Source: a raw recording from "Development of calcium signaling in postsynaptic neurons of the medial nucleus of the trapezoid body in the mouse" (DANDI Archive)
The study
MNTB neurons are glycinergic auditory brainstem relay cells, each driven by a giant glutamatergic synapse, the calyx of Held. The authors imaged calcium in brainstem slices from mice aged one day to three weeks, spanning hearing onset at about day 12, while giving transmitter receptor agonists or trains of electrical stimuli.

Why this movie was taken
It is one of many recordings made to compare receptor-mediated calcium signaling across ages. Here AMPA, an agonist of AMPA-type glutamate receptors, is applied to a slice from a female mouse at postnatal day 21. Application times and doses are not stored. Widefield GCaMP fluorescence brightens as calcium rises. Left: fluorescence, fixed contrast, not corrected for bleaching. Right: dF/F against each pixel's first 40 s, roughly bleach-corrected, background not subtracted (black -6%, dark grey no change, white +18%). Motion is uncorrected: paired light and dark edges suggest tissue movement, slowly darkening cells may be bleaching, and bands or uniform shifts may be optical. 100 frames, about 6 s apart (every second raw frame), 0 to 594.9 s; pixels binned 4x4. Scale not recorded; orientation may be rotated or mirrored.

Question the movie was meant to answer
Does fluorescence in MNTB cells change during a recording with AMPA application at this age, and if so where, when and how much?

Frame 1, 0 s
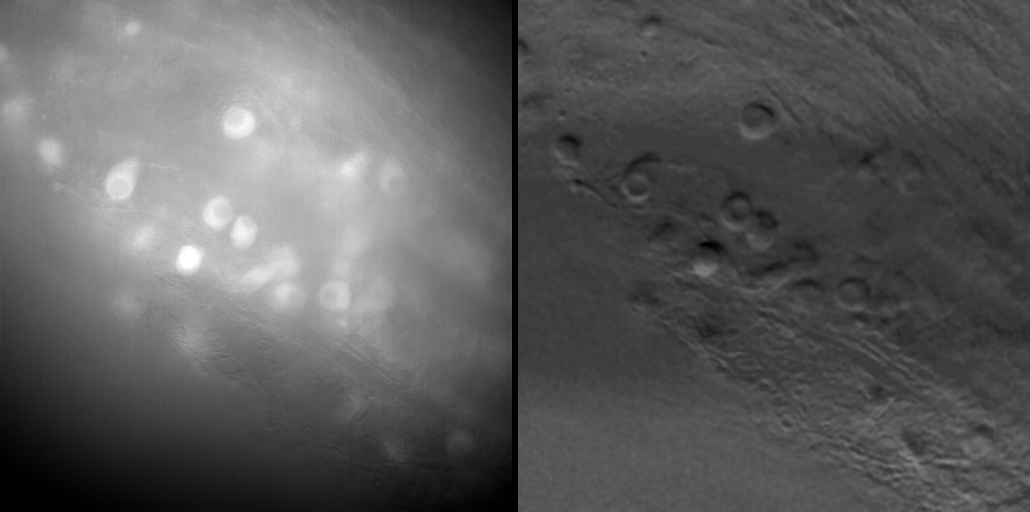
The MNTB principal neurons sit here as a scattered group of round, GCaMP-bearing somata among fibre tracts, about a dozen of them distinct. Several have a bright rim around a dimmer centre, as expected if the indicator fills the cytoplasm but is largely kept out of the nucleus. One soma tapers into a process, and thin neurites run nearby. The calyces that would wrap these cells are not resolved.

Normally, glutamate from the calyx opens AMPA receptors, and the depolarization fires a precisely timed spike that drives glycine release onto other auditory nuclei. Calcium enters mainly through voltage-gated channels, and partly through AMPA receptors lacking edited GluA2; pumps, exchangers and buffers then clear it. Applied AMPA bypasses the calyx, so it tests the neuron's own receptors and calcium handling. In other work, receptors and potassium conductances mature around hearing onset, which could limit this response by P21.

For now the cells appear to be at baseline. In dF/F the somata carry paired light and dark edges rather than uniform brightening, which fits a slight tissue offset from the baseline average, not calcium entry. One compact soma is brightest, probably from more indicator or higher resting calcium; intensity alone cannot separate these.

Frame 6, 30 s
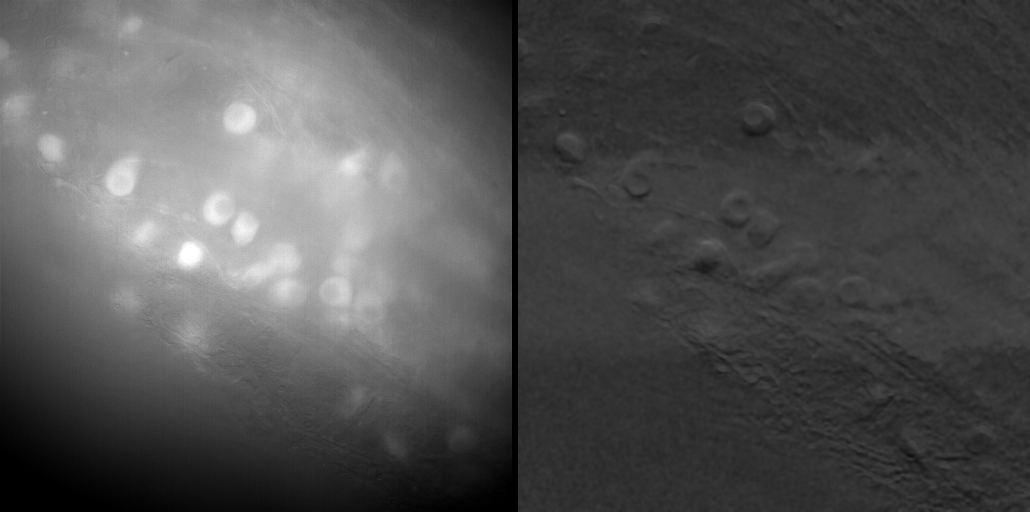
The MNTB neurons stay at rest through these 30 s, with no soma or group of somata showing a rise in calcium. The light and dark edges around the cells fade by about 18 s, then return reversed, most clearly on the brightest soma. Somata, neurites and fibre tracts all shift together by a few pixels, so the slice is drifting slowly; this supports the earlier reading of an offset. The near-blank dF/F at 18 s mostly means that the frame matches the baseline. The broad bands cross cells and empty tissue alike, so they are not cellular signals.

A flat baseline implies that calcium entry and extrusion are roughly balanced. In other work, low-threshold potassium channels hold mature MNTB neurons near rest, and slicing removes much of their sound-driven input. Sparse spikes could still go unseen, since single spikes may barely move GCaMP and sampling is every 6 s. Either AMPA has not yet reached these cells, or it has not yet produced a detectable response.

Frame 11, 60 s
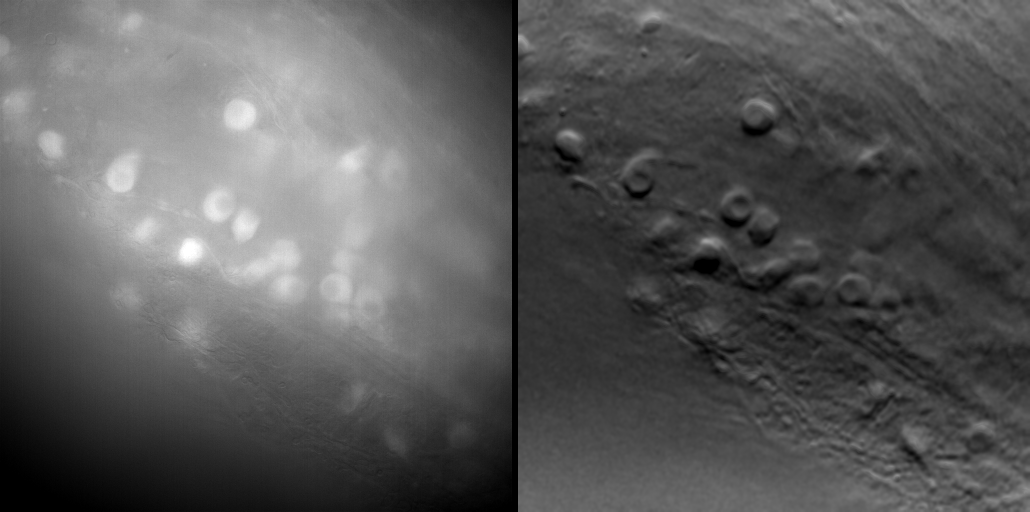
The MNTB neurons still show no calcium rise that can be separated from movement. Between 30 and 60 s each soma gains a stronger light edge on one side and dark edge on the other, with the same orientation in cells, neurites and fibre tracts, as the whole slice shifts a few pixels further the same way. Calcium entering through AMPA receptors or voltage-gated channels should instead fill the cytoplasm of individual somata and leave the fibres unchanged. One pale ring-shaped soma looks sharper, probably because the tissue is also moving slightly through focus.

The background lightens at 42 s, falls back at 48 s and lightens again, even where there are no cells, so this is optical rather than a network response.

The drift probably reflects settling or perfusion. Glutamate agonists can swell tissue by driving ion and water entry, but this movement began during baseline, so it is no evidence that AMPA has arrived. A small calcium change could be hidden beneath the edges.

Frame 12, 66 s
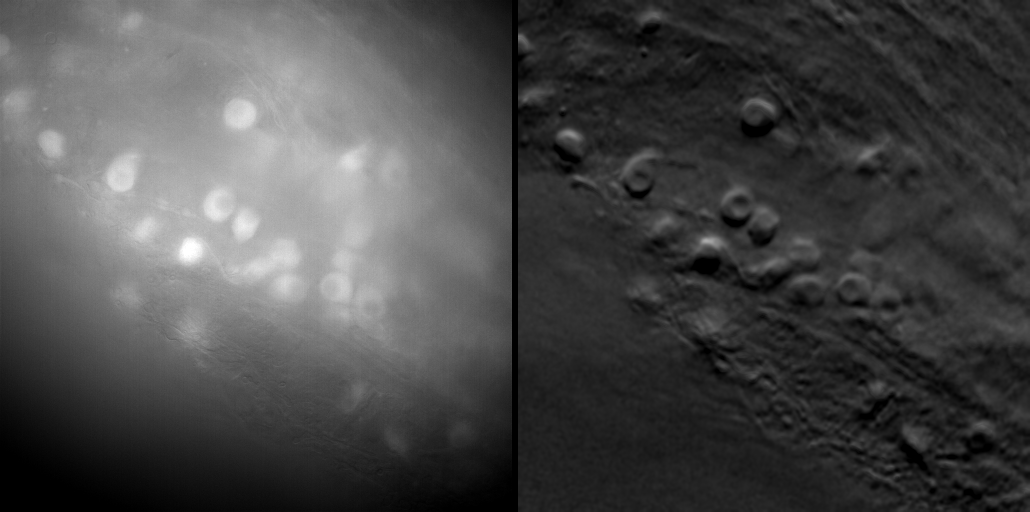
The MNTB neurons show no new calcium signal over these 6 s. The somata and neurites keep the same paired edges at nearly the same strength, because the slice moves on only by its usual small step, and no cell body fills in as it would if calcium entered its cytoplasm.

The outer field darkens in dF/F by about 5%, including the cell-free area beyond the fibre tract, while the soma-rich centre hardly changes. Neither calcium extrusion nor reduced firing would dim empty tissue and spare the neurons, so this is the optical flicker seen at 42 to 48 s.

One blurred soma beside the fibre tract stays slightly lighter than its surroundings, without a clear dark partner edge. It was already so at 60 s, so it is not a fresh response; a small focus change is the likelier cause, though a weak, sustained calcium rise cannot be excluded. Whether AMPA has arrived remains unknown.

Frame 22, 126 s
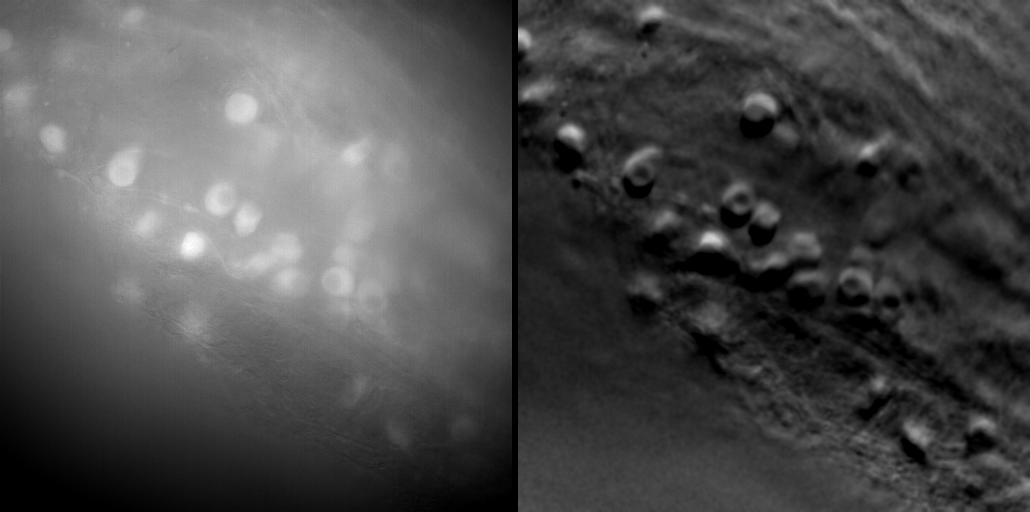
The MNTB neurons still show no AMPA response that can be separated from movement. From 66 to 126 s the somata, neurites and fibres keep moving the same way at a nearly constant pace. Each soma's light cap and dark opposite edge therefore strengthen together, gradually and with no sudden onset. Calcium entry would instead lighten the whole cytoplasm, and none of the cells does this.

The blurred soma beside the fibre tract now has a dark partner edge, which weakens the earlier suggestion of a small calcium rise there.

The dark sides outgrow the light ones, and the haze among the somata darkens. The soma-rich tissue has lost about 6% of its fluorescence since the start, and the cell-free area only about half as much, so indicator-rich tissue is probably bleaching faster than the correction allows, with focus change contributing. A fall in resting calcium is possible but not needed to explain it. The outer fibres and cell-free area lighten only as the flicker at 66 s passes. Such slow dimming could mask a weak rise, so AMPA's arrival remains unknown.

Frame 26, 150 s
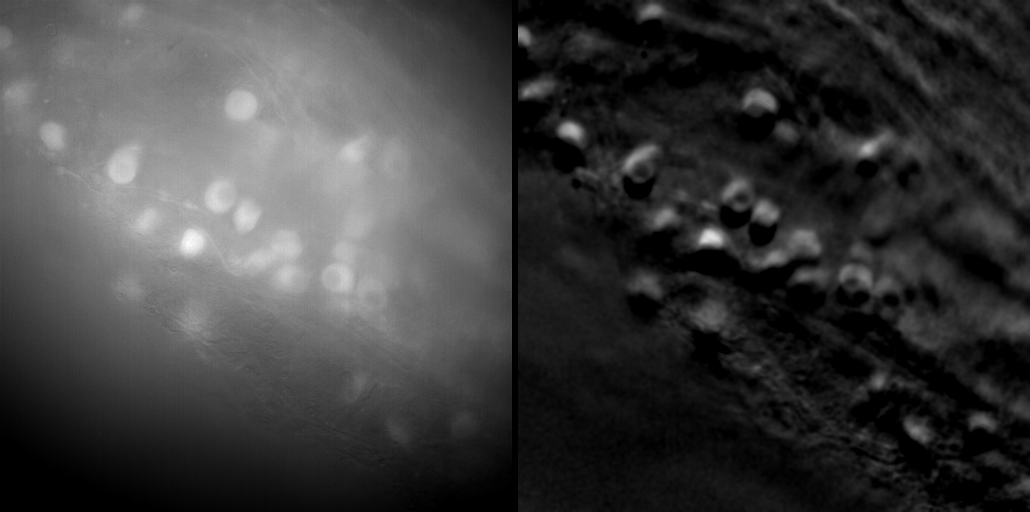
The MNTB neurons still show no AMPA response that stands apart from drift and optical change. From 126 to 150 s the somata keep moving in the established direction, and each has a light cap on its leading side and a deeper dark edge behind; none fills in evenly as calcium entry would predict. Followed as it moves, the brightest soma keeps its brightness to within about 1%.

The sharp step at 150 s is a darkening of the outer field by 4 to 5%, including the cell-free area beyond the fibres, while the soma-rich centre hardly changes. With so little GCaMP signal in cell-free tissue, a drop in neuronal calcium cannot explain it; this is probably the optical flicker seen at 66 s.

One ring-shaped soma at the end of the group slowly gains about a tenth in brightness over its surroundings by 144 s. With no sudden onset and none of its neighbours joining it, a focus shift or overlap with a blurred cell fits better than calcium, though a small rise cannot be excluded. If AMPA has arrived, the P21 cells are not responding with a large calcium load.

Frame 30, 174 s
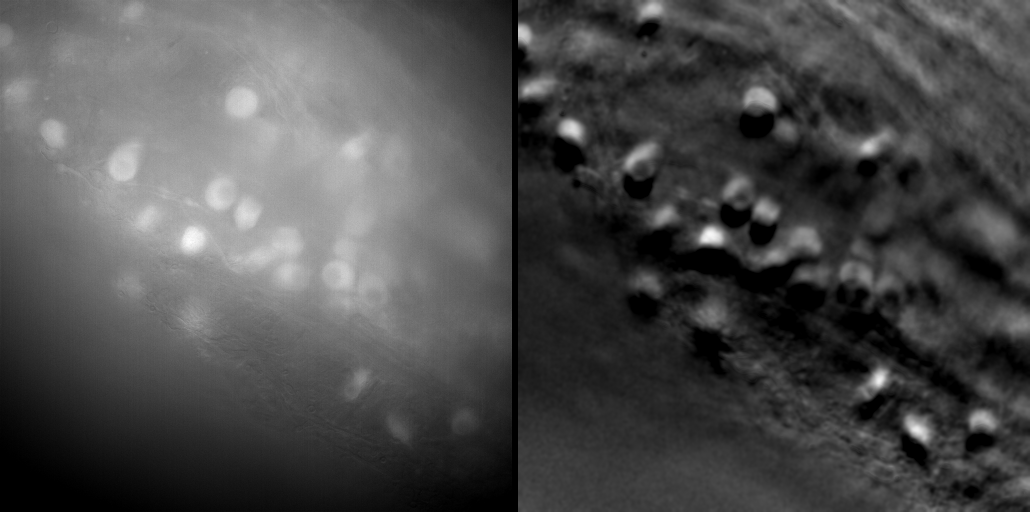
Three MNTB neurons now take up calcium abruptly, in what is most likely their response to AMPA. Between 168 and 174 s, three dim somata at one end of the group, along the fibre tract, lighten together. Followed as the slice drifts, each had been steady for over a minute; in this one 6 s step its glow above the surrounding haze rises by about 60% in the elongated cell nearest the group and by about 25% in the other two. A blurred patch on the same side lightens too, probably an out-of-focus soma.

Drift does not explain this, because the slice keeps its slow, even pace through the step. Nearby fibres stay equally sharp, so a focus jump is unlikely too. The brightest soma and its neighbours do not change. In another P21 slice of this collection given AMPA, somata brighten at much the same time (174 to 186 s), which fits drug arrival.

AMPA-receptor depolarization probably opens voltage-gated calcium channels. Some entry may be direct, since calyx synapses in the MNTB use AMPA receptors with little GluA2, which pass calcium (PMC6961283).

The one-sided start could mean that AMPA is arriving from that side, or that these cells are more accessible or responsive. The recovery of the outer field by 162 s, including cell-free areas, is again optical.

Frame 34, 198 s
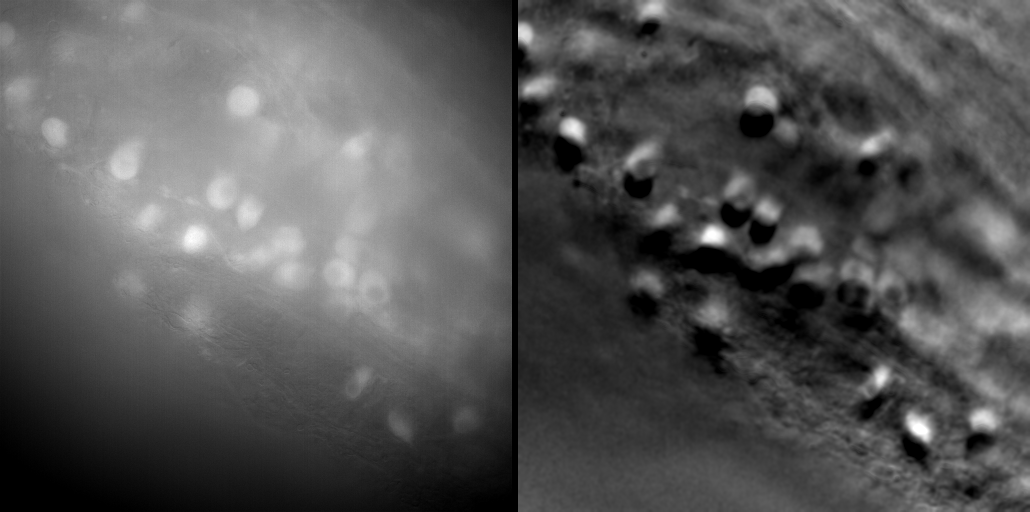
The calcium response persists and spreads locally at one end of the MNTB group, while the main group does not join in. Along the fibre tract, the soma nearest the group peaks at 174 to 180 s and has already lost about a quarter of its rise by 198 s. The other two keep climbing, to about 40 to 50% above their earlier glow.

The blurred tissue between them and the ring-shaped neurons barely lightens at 174 s, then gains 3 to 4% at 180 s and nearly 6% by 192 s. It probably comes from out-of-focus somata and dendrites. Around the outer ring-shaped neuron the gain is only about 2%, some of it probably blur from that haze. The compact brightest soma, its ring-shaped neighbour and the large round soma stay within about 0.2% when followed with the drift.

This spread over 6 to 18 s would fit AMPA diffusing in from that side, or deeper cells receiving it later. The climb after onset means that calcium entry still exceeds extrusion in two cells, while extrusion, or receptor desensitization, is already gaining in the first. The slice also moves a little sideways, which keeps dark trailing edges behind the cells but does not produce their rise.

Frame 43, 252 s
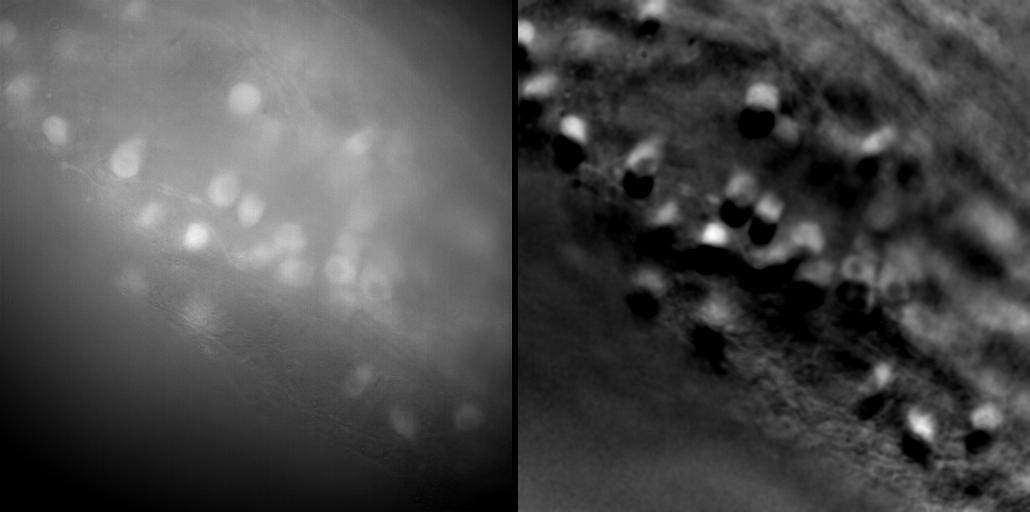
The calcium response peaks and recedes without recruiting the rest of the MNTB group. The second and third somata along the fibre tract peak at about 204 s, roughly 50% and 40% above their earlier glow. By 252 s the soma nearest the group keeps about 30% of its rise, the middle one about half and the third about 70%. The haze beside them falls too, from nearly 6% to just over 3%.

A decline shared by three somata and the tissue between them, each at its own rate, fits extrusion by pumps and exchangers overtaking calcium entry as AMPA receptors desensitize or the drug washes away. With no record of the application, these causes cannot be separated. The different rates may reflect unequal AMPA exposure, receptor number or calcium clearance.

Drift continues, slower than at the start, and still leaves a dark edge behind each cell; the ring-shaped neurons show overlapping light and dark rings for the same reason. The brightest soma and its neighbours show no delayed rise. The darkening of the outer field at 210 s includes cell-free tissue and is optical.

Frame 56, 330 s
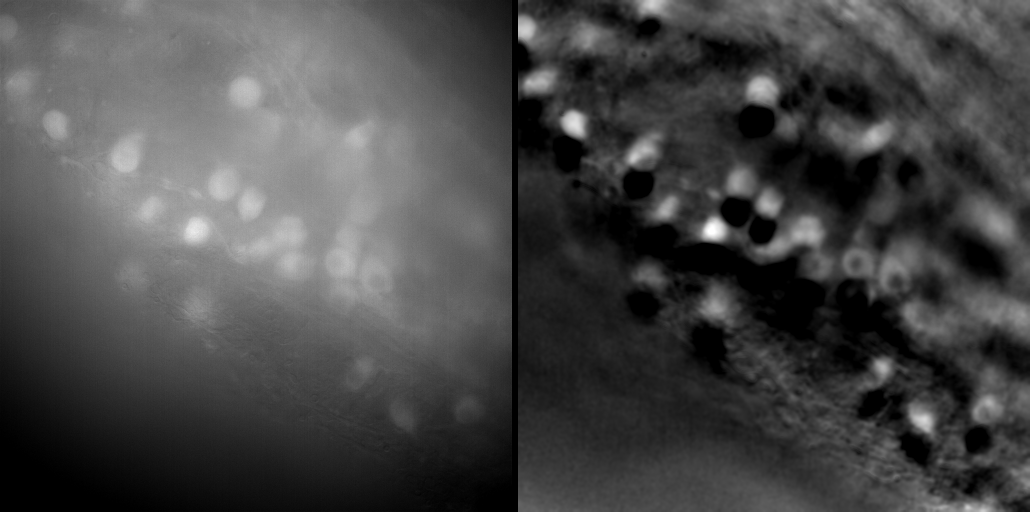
The responding MNTB neurons continue to recover as calcium falls back. By 330 s the fibre-tract soma nearest the group has returned almost to its level before 174 s, while the middle and third somata keep about 40% of their rises. Extrusion now appears to outpace entry in all three, with the first clearing fastest or receiving AMPA for the shortest time.

The third soma also changes from a solid light patch into a ring with a dim centre, probably the cytoplasm around a nucleus that largely excludes GCaMP. Displacement and slow focus change contribute to this shape, so its remaining brightness is less certain as a measure of calcium.

The two neighbouring ring-shaped neurons show clearer light rims in dF/F as the dark areas behind them deepen, which fits displacement and focus better than new calcium entry.

The compact brightest soma and the far cells show no rise. The dimming around 288 s includes cell-free tissue and is optical. No second response appears: calcium is being cleared in the cells that responded, and any rise in the others is too small to detect.

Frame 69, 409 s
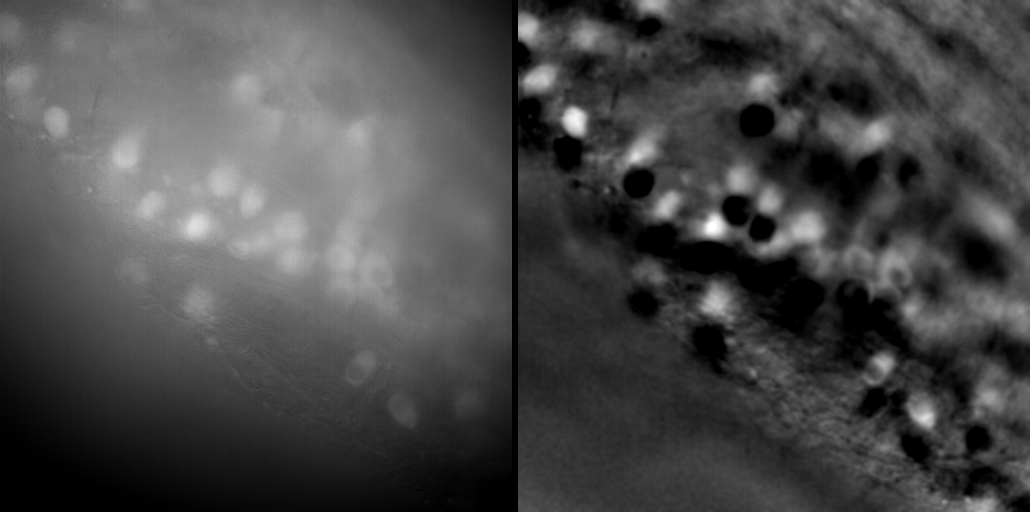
The MNTB neurons show no new calcium rise; what changes most is which cells lie in focus. The large round soma set apart from the main group holds until about 373 s, then its light cap fades step by step while its outline blurs in raw fluorescence. Faster calcium extrusion could dim a cell, but it would not soften its edge, so this soma is probably leaving the focal plane. The compact brightest soma blurs as well.

Along the fibre tract, the soma nearest the main group sharpens into a cytoplasmic ring around a dim nucleus and the middle one becomes clearer, while the third loses the ring it showed at 330 s. These opposite changes among neighbours suggest that the slice is moving unevenly in depth.

The first of these somata stays near its level before 174 s, so its recovery from the AMPA response looks complete. The middle one still glows more than before, but it is also better focused, so residual calcium cannot be told from focus; the third's fall is likewise mixed with its blurring.

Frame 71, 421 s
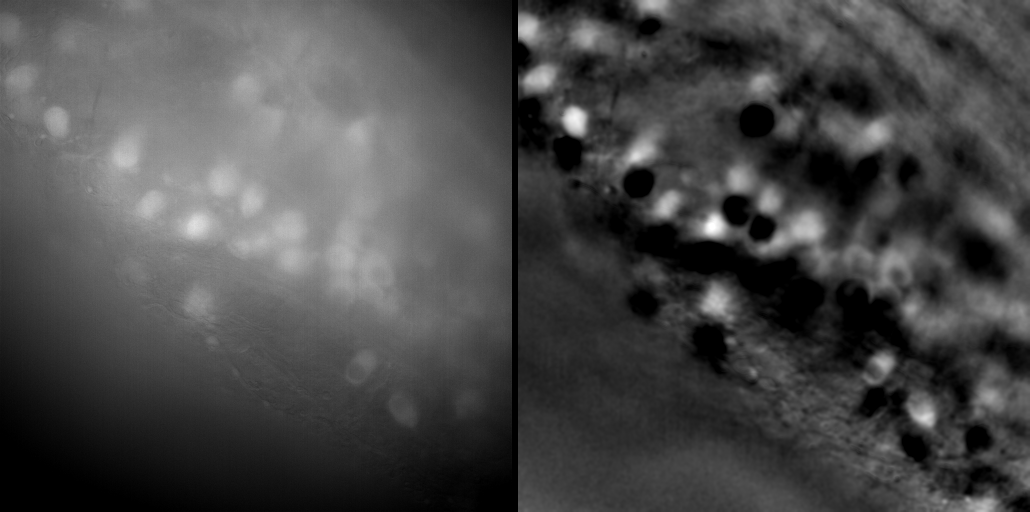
The MNTB neurons show no calcium rise over these 12 s, and most somata keep the same paired edges, as the slice now creeps at about a third of its starting speed. The fibre-tract soma with the cytoplasmic ring and its elongated neighbour also hold steady.

The clearest local change is in one pale soma on the fibre-tract side of the group, away from those two. Its light patch fades stepwise through 415 and 421 s, and the cell becomes fainter in raw fluorescence, while the dark trailing edge stays. Calcium extrusion could dim a single neuron, but this cell showed no preceding rise clear of movement, and a small ring-like structure near the main group blurs at the same time. Continued uneven movement through focus is therefore the likelier cause.

The cell-free area beyond the fibres changes in broad bands, which is optical. With no coordinated cytoplasmic brightening, there is no second AMPA response here.

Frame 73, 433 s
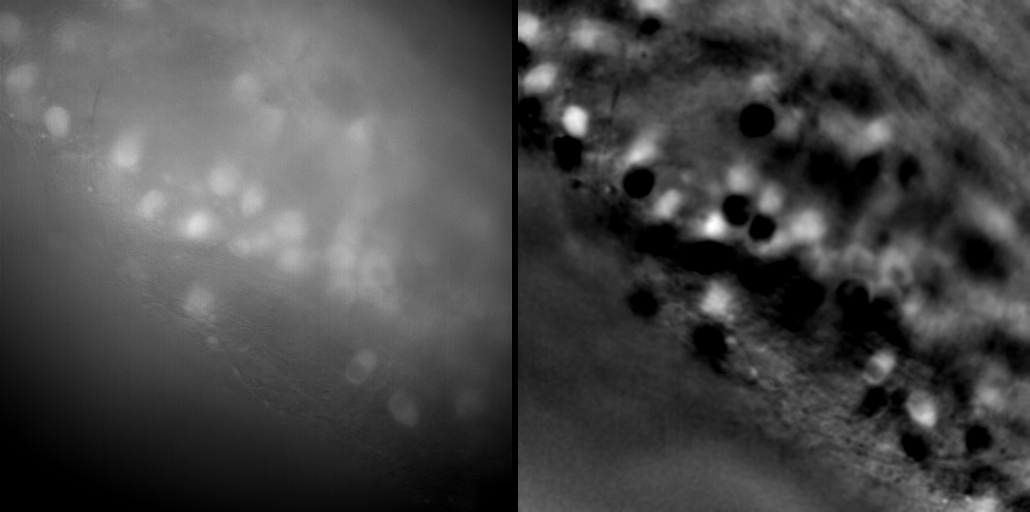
The MNTB neurons show no calcium rise over these 12 s, and nearly all somata keep the same light and dark edges while the slice creeps on slowly. The brightest soma and the elongated cells along the fibre tract hold steady, with no sign of new calcium entry.

The pale soma that faded by 421 s does not recover; its remaining light patch weakens slightly, and fine ring-like structures beside the fibres also lose definition. Because nearby structures soften together, slow movement through focus still explains this better than calcium extrusion from one neuron.

The darkening at 427 s spans cell-free tissue and largely reverses by 433 s, so it is optical. The flat signal along the fibre tract fits cells that have largely cleared their earlier calcium load. In the main group, which never visibly responded, potassium conductances and extrusion could be limiting calcium at this age, or too little AMPA may have reached those cells.

